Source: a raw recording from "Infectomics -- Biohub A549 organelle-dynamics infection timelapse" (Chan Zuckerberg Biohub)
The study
An archive of live A549 human lung adenocarcinoma cells carrying fluorescent reporters, imaged in 3D over time on Mantis, a correlative label-free and light-sheet microscope, with or without flavivirus infection. With this marker, 45 fields of Zika virus infection (MOI 5) and 9 uninfected fields were filmed.

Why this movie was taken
It is one Zika-infected field (well B3) of that collection, not chosen for what it shows; uninfected fields from well A2 are the comparison. Left panel: fluorescence, green = SEC61B (endoplasmic reticulum), magenta = pAL17 (viral infection reporter). From general knowledge, not the record, such sensors are anchored in the ER and are designed to move into the nucleus once cut by the viral protease. Right panel: label-free phase of the same field, one plane. 0.260 µm per pixel; 57 frames, 30 min apart, 5 to 33 h after infection (taking the archive's time as that of the first frame). Nine frames are empty and shown black. Fluorescence is a projection that may not span the whole cell depth, shown with gamma 0.7; bright parts can saturate. Bleaching, drift and focus are uncorrected.

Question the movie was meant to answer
Do the reporter's distribution, the ER and cell shape or number change over these hours, and if so when and in which cells?

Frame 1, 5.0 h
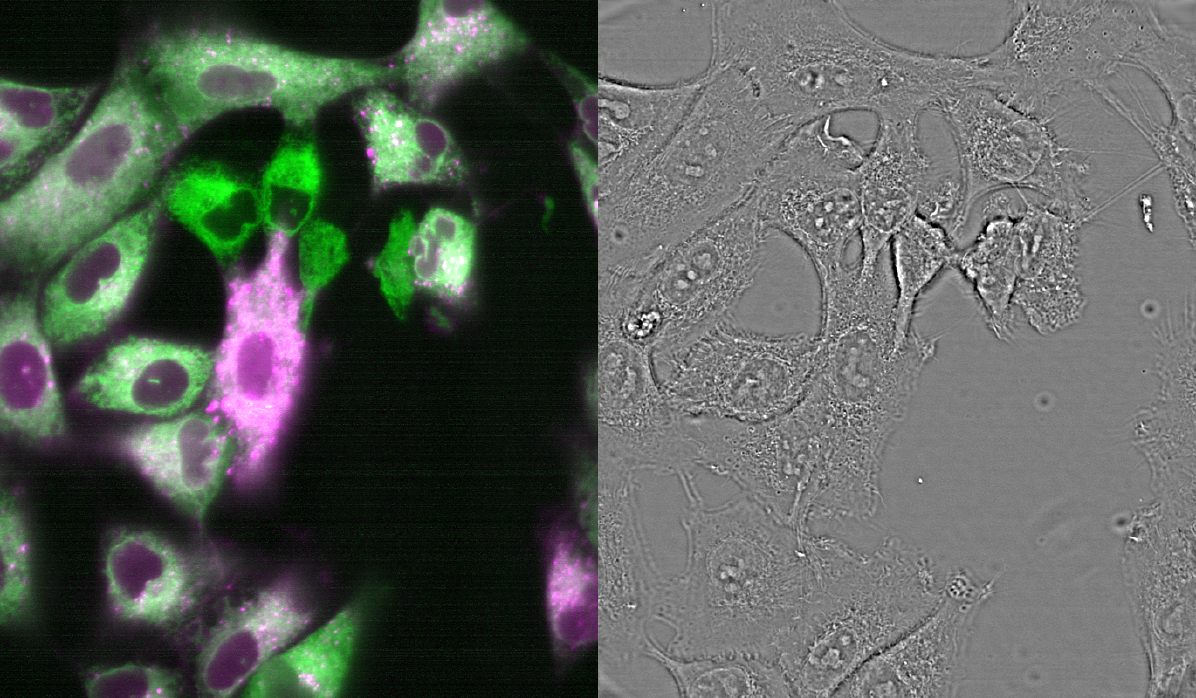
These are A549 lung epithelial cells whose ER, marked by the translocon subunit SEC61B, is the organelle Zika virus takes over. In other work, flavivirus RNA is translated at the ER into one polyprotein, which the viral NS2B-NS3 protease helps cut, and replication proceeds in pockets of remodelled ER membrane. pAL17 probably exploits that protease, like a published ER-anchored reporter whose fluorescent part enters the nucleus once cut (PMC9640912). The movie therefore asks which cells build up protease activity, and whether ER collapse, rounding or loss follows.

At 5 h most cells still look structurally intact. SEC61B fills the cytoplasm and outlines the nuclear envelope, whose infoldings probably make the lobed nuclei and the short intranuclear streak in one cell. Phase shows mostly flat, spread cells with clear nucleoli bordering open substrate, though a few near the centre are contracted and sharp-edged.

Reporter expression varies widely: one elongated cell is loaded with pAL17, while the compact SEC61B-rich cells beside it have almost none and may be unable to report infection. Many nuclei already carry modest pAL17 signal, in several exceeding SEC61B there. Nuclei in uninfected cells of well A2 carry a similar signal at this time, so it is probably baseline leakage or out-of-focus reporter rather than early cleavage, and each cell's later nuclear-to-cytoplasmic change matters most. Bright pAL17 puncta may be aggregates or lysosomes.

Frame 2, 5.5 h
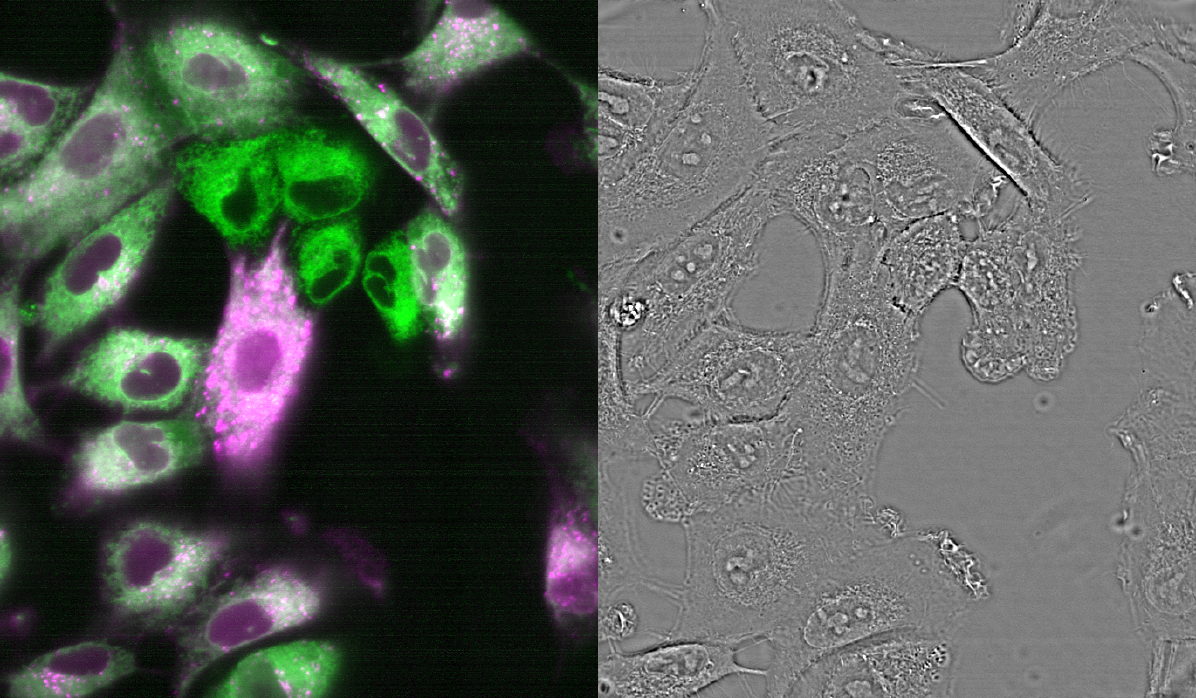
The cells are mainly reshaping and moving, with no sign yet of viral damage. The compact SEC61B-rich cells near the centre have spread: their ER opens from dense masses into a wider meshwork around clearer nuclear envelopes, and in phase the contracted, sharp-edged bodies flatten into broad, rounded lobes facing open substrate. Actin-driven protrusion and new adhesions probably pull the ER outward along microtubules. The contraction I noted at 5 h was therefore reversible, which argues against early cell death; recent division or handling could explain it. The neighbour above has meanwhile drawn into a narrow spindle with a steep edge, so contraction and spreading coexist.

pAL17 shows no convincing shift into nuclei. The heavily loaded cell keeps most of its reporter in the cytoplasm, and nuclei of the SEC61B-rich cells stay almost empty of it. The SEC61B-positive streak persists within one nucleus, supporting a stable nuclear-envelope infolding.

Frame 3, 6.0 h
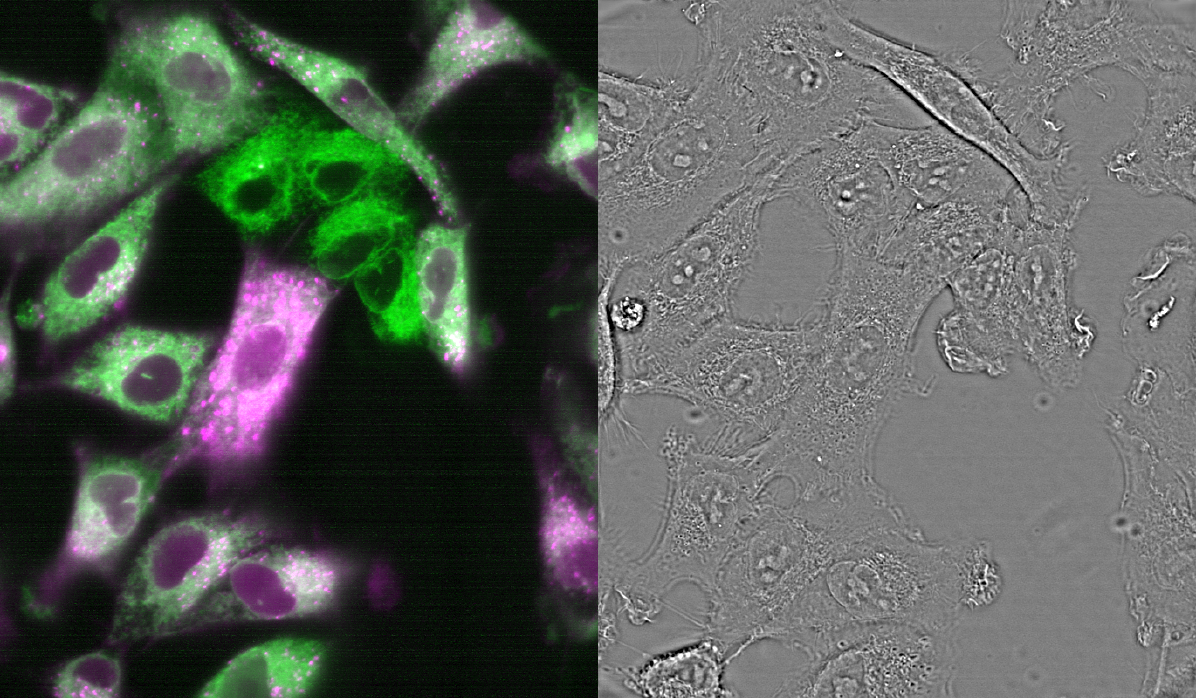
The cells are still migrating and trading shapes, and infection has not visibly disturbed the ER. The cell heavily loaded with pAL17 has replaced its spiky upper end with a broad, blunt edge, leaving a thin strand, probably a retraction fibre, toward its SEC61B-rich neighbour, while a narrow process extends from its other end. The neighbour with the cleft nucleus has swung away and elongated downward; its nucleus keeps the cleft despite this displacement, which supports a stable infolding. The spindle cell has stretched further, and the spreading SEC61B-rich cells now overlap with an open ER mesh, while in phase their free lobe has become ruffled, probably by actin.

pAL17 shows no clear nuclear gain: the loaded cell's nucleus remains dimmer than its cytoplasm. Its bright puncta persist but are rearranged, and many look round, which fits endosomes or lysosomes, though aggregates remain possible. Protease activity is either absent or too low to detect here.

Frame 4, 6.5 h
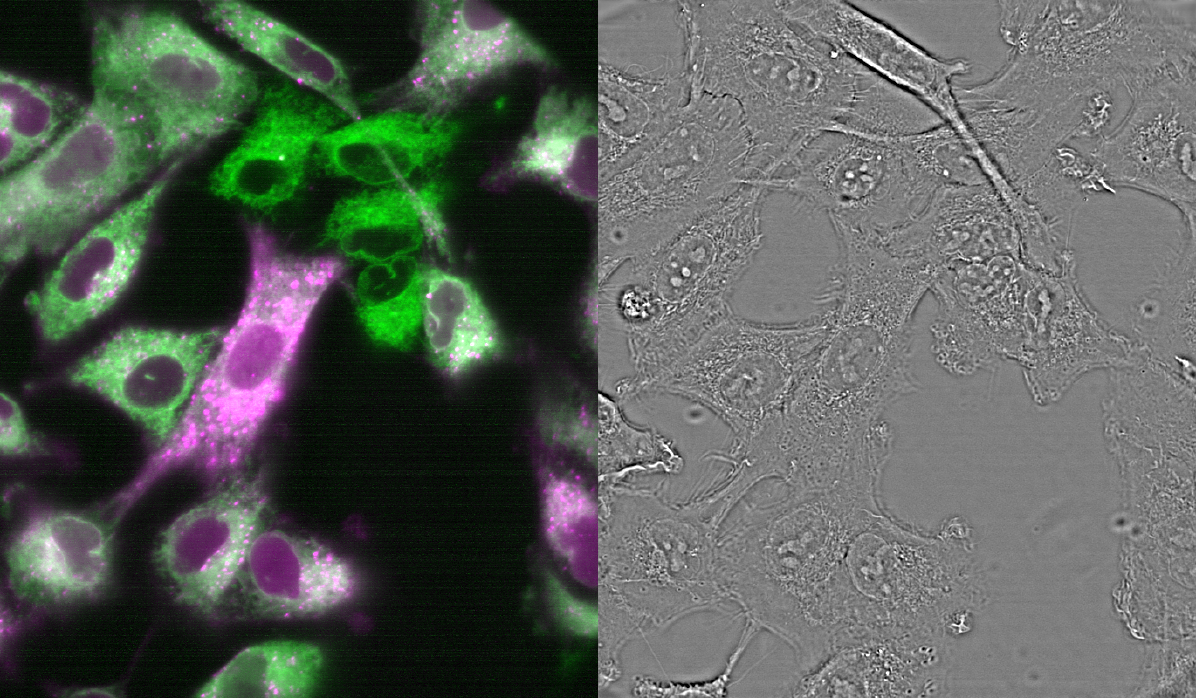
The cells are still remodelling quickly through migration, with the ER following their shape and no visible viral injury. The spindle cell has pulled its body and nucleus back from the SEC61B-rich group, leaving a long, thin tail across them. Only a faint strand of SEC61B remains in that tail, so most ER has moved with the body, probably because actomyosin contraction outpaced release of the distal adhesions.

The heavily pAL17-loaded cell has narrowed and extended its tapered lower process, with puncta crowding its base. The cleft-nucleus cell did the reverse, withdrawing its downward extension and broadening while keeping the cleft. Among the SEC61B-rich cells, gaps have opened and the ruffled free lobe has smoothed, while the neighbour beside it spreads a new lobe onto open substrate.

pAL17 still gives no clear sign of cleavage: the loaded nucleus stays dimmer than its cytoplasm, and the paired lower cells keep the nuclear signal they already had.

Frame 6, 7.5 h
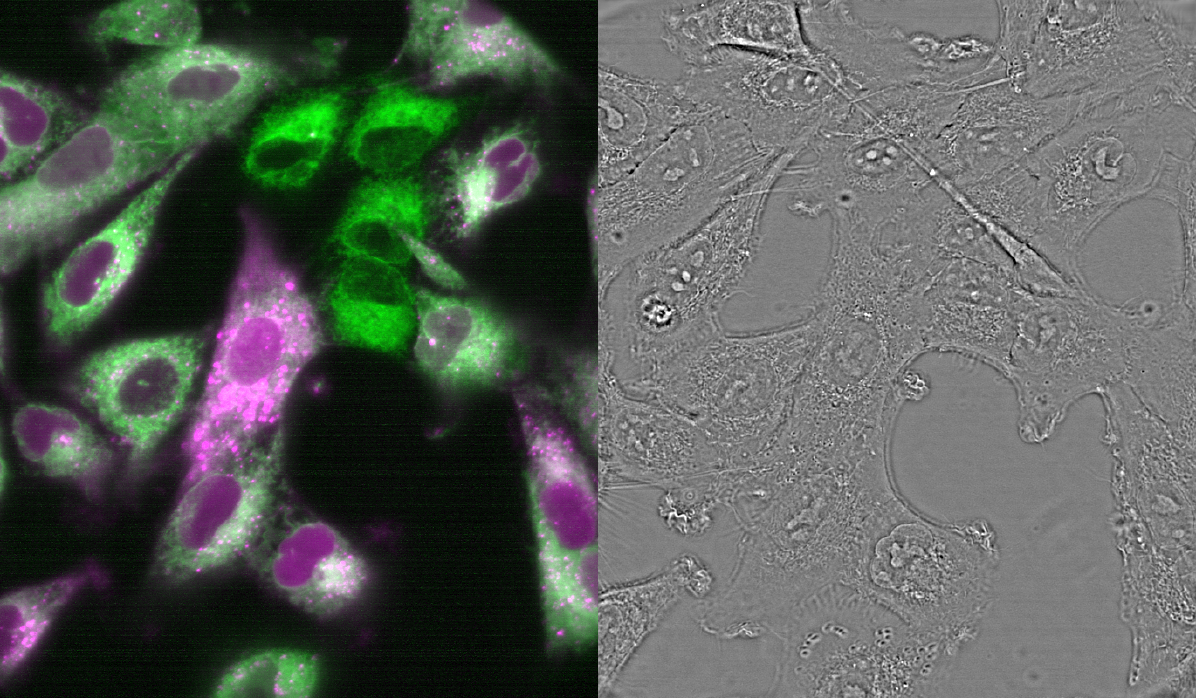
The cells keep migrating, and the forces that move them seem to reshape nuclei and sort the ER. As the spindle cell draws its body further away, its tail stays connected as a thread in phase, but SEC61B gathers in a swollen tip that also carries a pAL17 punctum. I had thought most of the ER left with the body; a sizeable pocket has stayed behind, probably because the tip is still adhered.

Nuclear folds also look less permanent than I proposed. The cleft-nucleus cell has left the field at the far left, so its cleft can no longer be followed, but deep notches now appear in one of the paired lower nuclei and in a cell that migrated in from the right, its ER massed on one side; at 7 h that second nucleus was still smooth. The short streak inside another nucleus, next to the loaded cell, persists, so some infoldings last for hours while others form within half an hour.

The loaded cell tapers at its upper end and withdraws its lower process. Its nucleus is still no brighter than the punctate cytoplasm, so cleavage is not yet evident.

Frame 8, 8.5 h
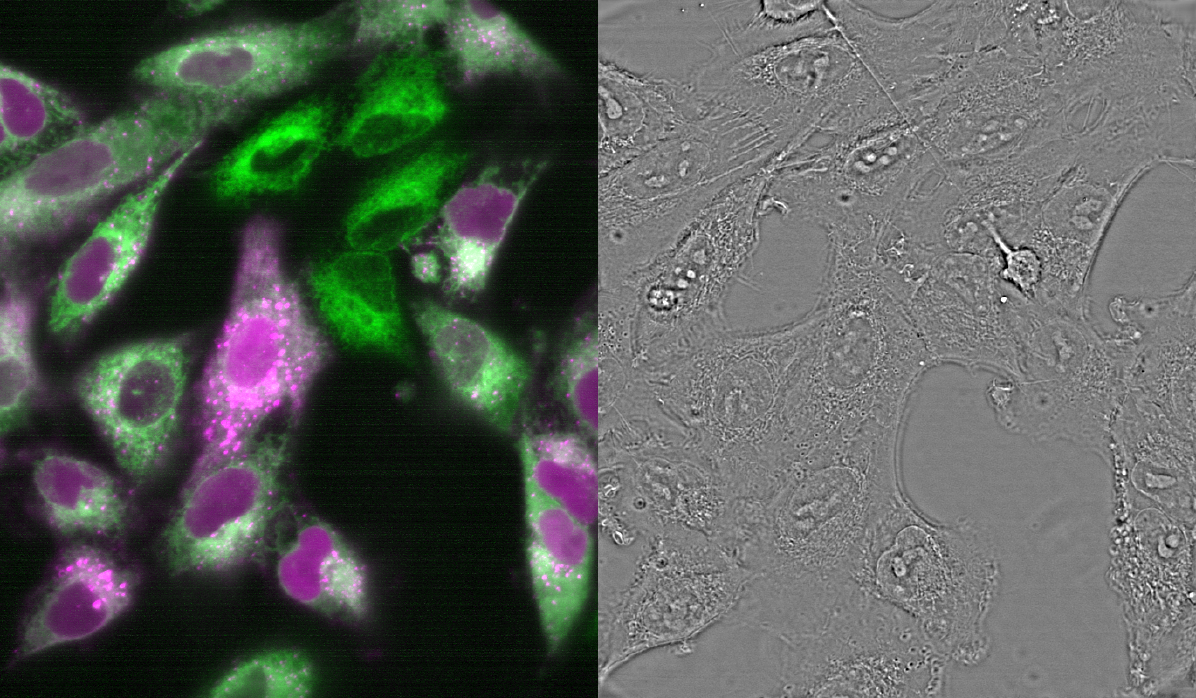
The spindle cell's stranded tip has probably lost its adhesions: over the hour its elongated SEC61B-containing pocket shortens, then rounds into a compact body with a short stalk in phase. Cortical tension could do this; whether the remaining thread still connects it, or it has become a cell fragment, is unclear.

Nuclear folding is dynamic. In the cell that arrived from the right, the deep notch largely opens as the cell lengthens and its ER sends out strands. In the lower paired cell the notch persists, with ER packed into it, probably around the centrosome. In the streak-bearing nucleus a short bar remains.

The heavily pAL17-loaded cell gives a first hint of nuclear gain: its nucleus now exceeds the diffuse cytoplasm between puncta, partly because the cytoplasm has faded since 5 h and partly because the nucleus has brightened since 7 h. It is not alone. The elongated cell to its upper left, whose nucleus was dimmer than its cytoplasm at 5 h, now has a nucleus clearly brighter than its cytoplasm, and the other lower paired nucleus has drawn level. Early protease cleavage in several cells could explain this, though cell thickness or focus could contribute; the streak-bearing nucleus still lags. The ER remains intact.

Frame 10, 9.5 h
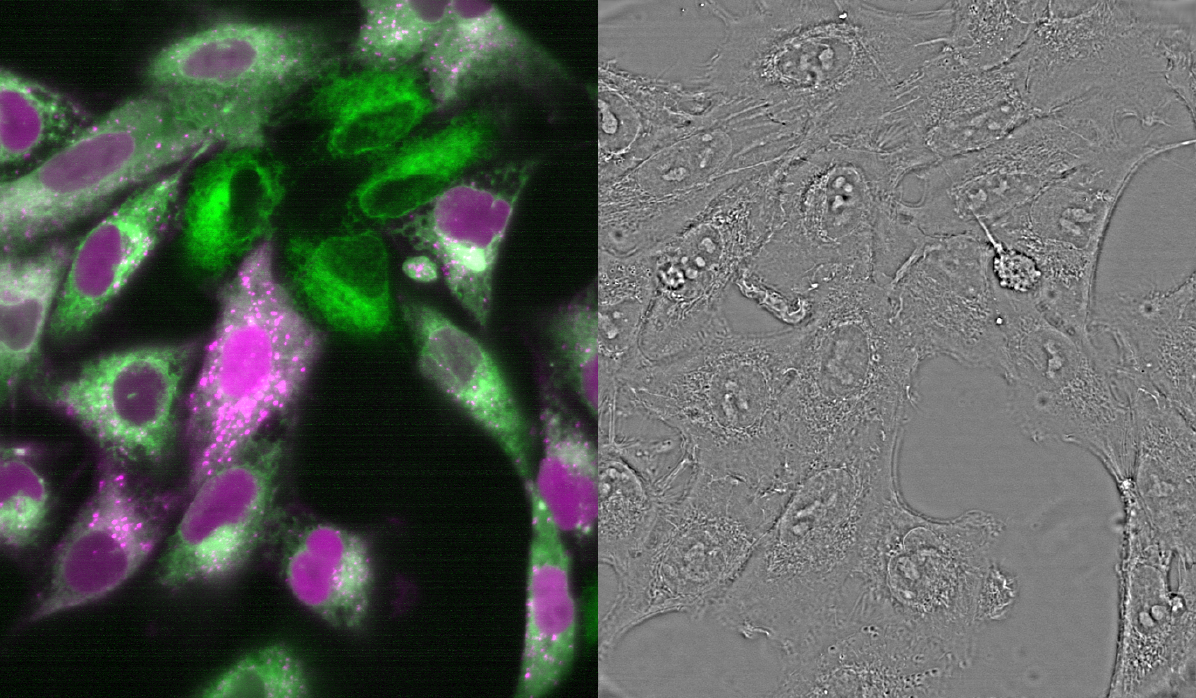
The heavily pAL17-loaded cell now makes a stronger case for viral protease activity: its nucleus has brightened into a fill that clearly exceeds the diffuse cytoplasm, extending the hint at 8.5 h. The rise is spreading through the field. The elongated upper-left cell and the paired lower cells have brighter nuclei than an hour before, and the streak-bearing cell may be following, since its patchy, dim nucleus carries more pAL17 than at 7 to 8 h. Cleaved reporter entering these nuclei would explain all of them, and such a shared rise is harder to blame on focus or cell thickness. The cell to the right with a pale nucleus shows no comparable gain while it stretches into a long tail, so the response is uneven between cells.

The ER stays reticular, with no sign of collapse. In the loaded cell, pAL17 puncta spread into the tapering upper process, which fits vesicles moving along microtubules, but they could also be carried by the cell's reshaping.

The stranded SEC61B pocket remains compact on its stalk, and its surface has become knobbly in phase, suggesting blebbing. The pAL17-poor, SEC61B-rich cells keep spreading and moving apart.

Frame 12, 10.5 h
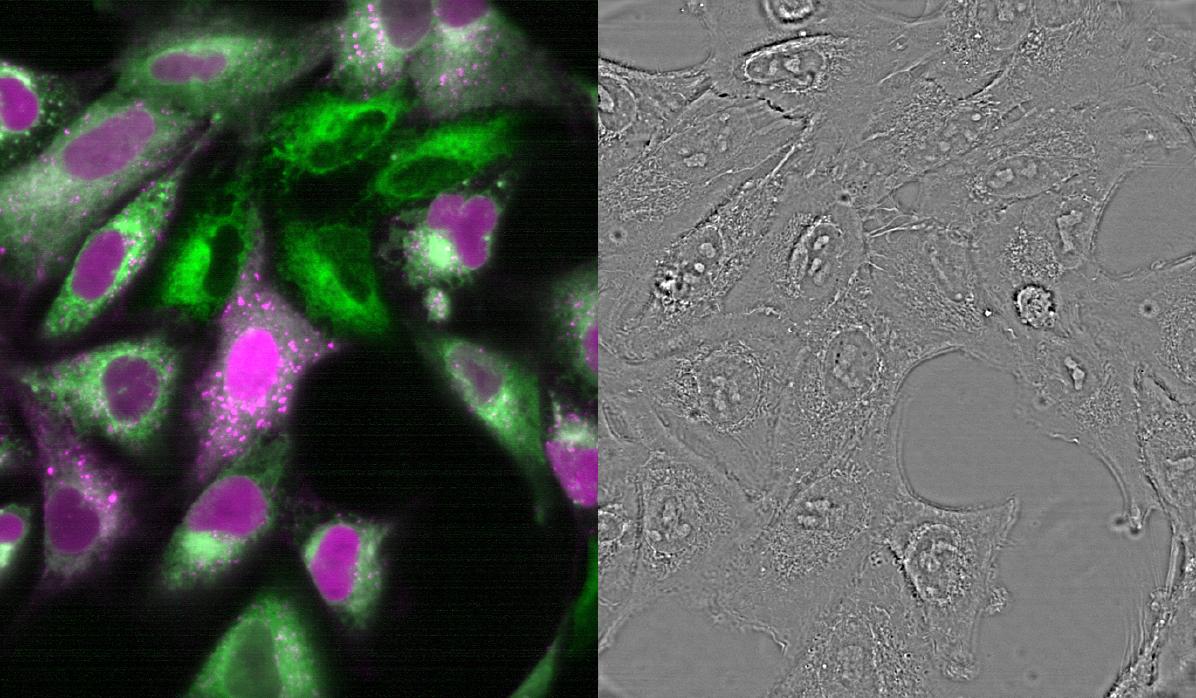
Nuclear pAL17 keeps rising in most reporter-expressing cells, as spreading protease activity would predict. The heavily loaded cell's nucleus has doubled over its diffuse cytoplasm and now saturates, so its even look says little about its interior. The streak-bearing nucleus, dimmer than its cytoplasm until 9.5 h, has just overtaken it, and the upper-left and lower paired nuclei reach more than twice theirs. Two hours of steady increase make a brief focus artefact unlikely. The pale nucleus on the right looks richer in pAL17 relative to SEC61B, a possible early gain needing confirmation. The ER shows no collapse, and the loaded cell still extends a pointed process toward open substrate.

Nuclear shape remains plastic. The bilobed lower nucleus rounds into one oval, while the cell that arrived from the right withdraws its lower process and its nucleus becomes notched beside massed ER, probably through cytoskeletal forces around the centrosome.

The stranded SEC61B pocket loses its visible stalk and drifts, so it is probably now a detached fragment. The pale-nucleus cell's tail also separates from the elongated cell below, which moves away and widens the gap.

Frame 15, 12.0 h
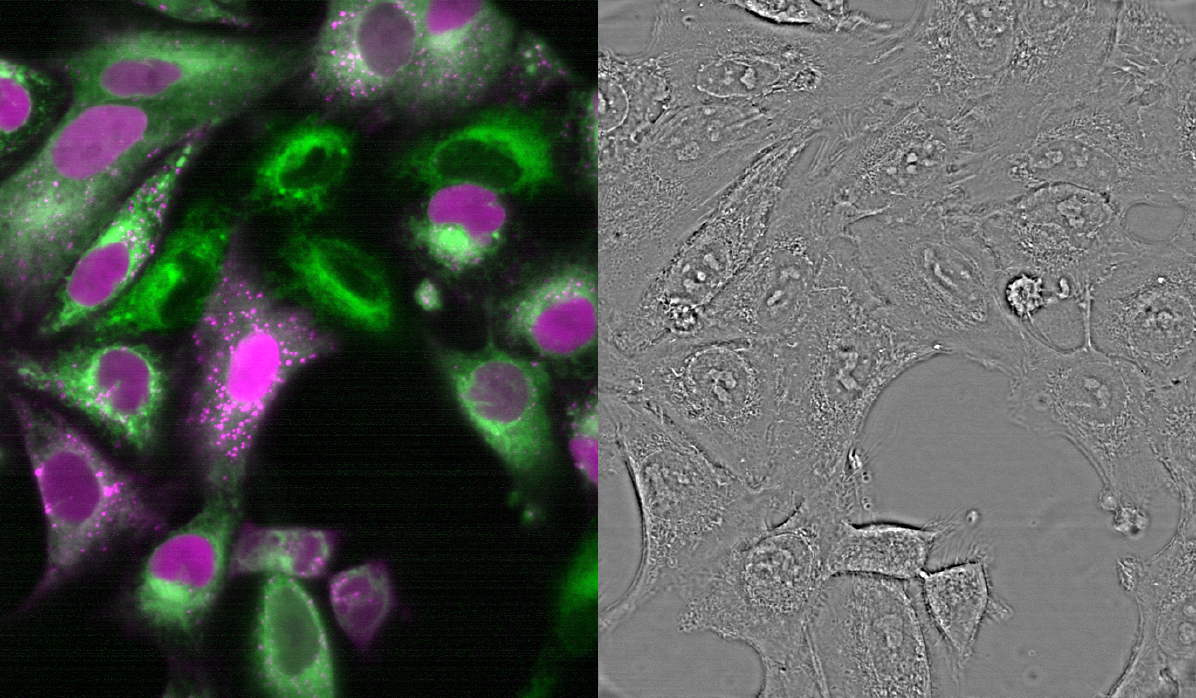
The lower paired cell probably divides, completing the visible steps within about an hour. At 11 h it still has an intact, pAL17-filled nucleus. By 11.5 h it has drawn into a steep-edged teardrop with short fibres at its margin, and pAL17 has spread through the cytoplasm around SEC61B patches, as expected if the nuclear envelope breaks down and releases soluble reporter. At 12 h two small, angular cells lie in its place, both carrying ER and pAL17. Chromosomes are unlabelled, so I infer mitosis from this sequence. Division therefore lowers nuclear pAL17 without any loss of protease activity, and reimport could later mimic an infection response. The daughters' sharp edges also support recent division for the compact cells at 5 h.

Cells that do not divide supply cleaner evidence of cleavage: the streak-bearing nucleus now holds more than twice its cytoplasmic pAL17, having doubled its own signal since 7 to 8 h. The loaded cell keeps its bright nucleus and many puncta. The pale nucleus on the right rounds up and gains SEC61B-positive folds but shows no clear pAL17 rise after 10.5 h. The surviving paired nucleus folds, then notches, beside its massed ER.

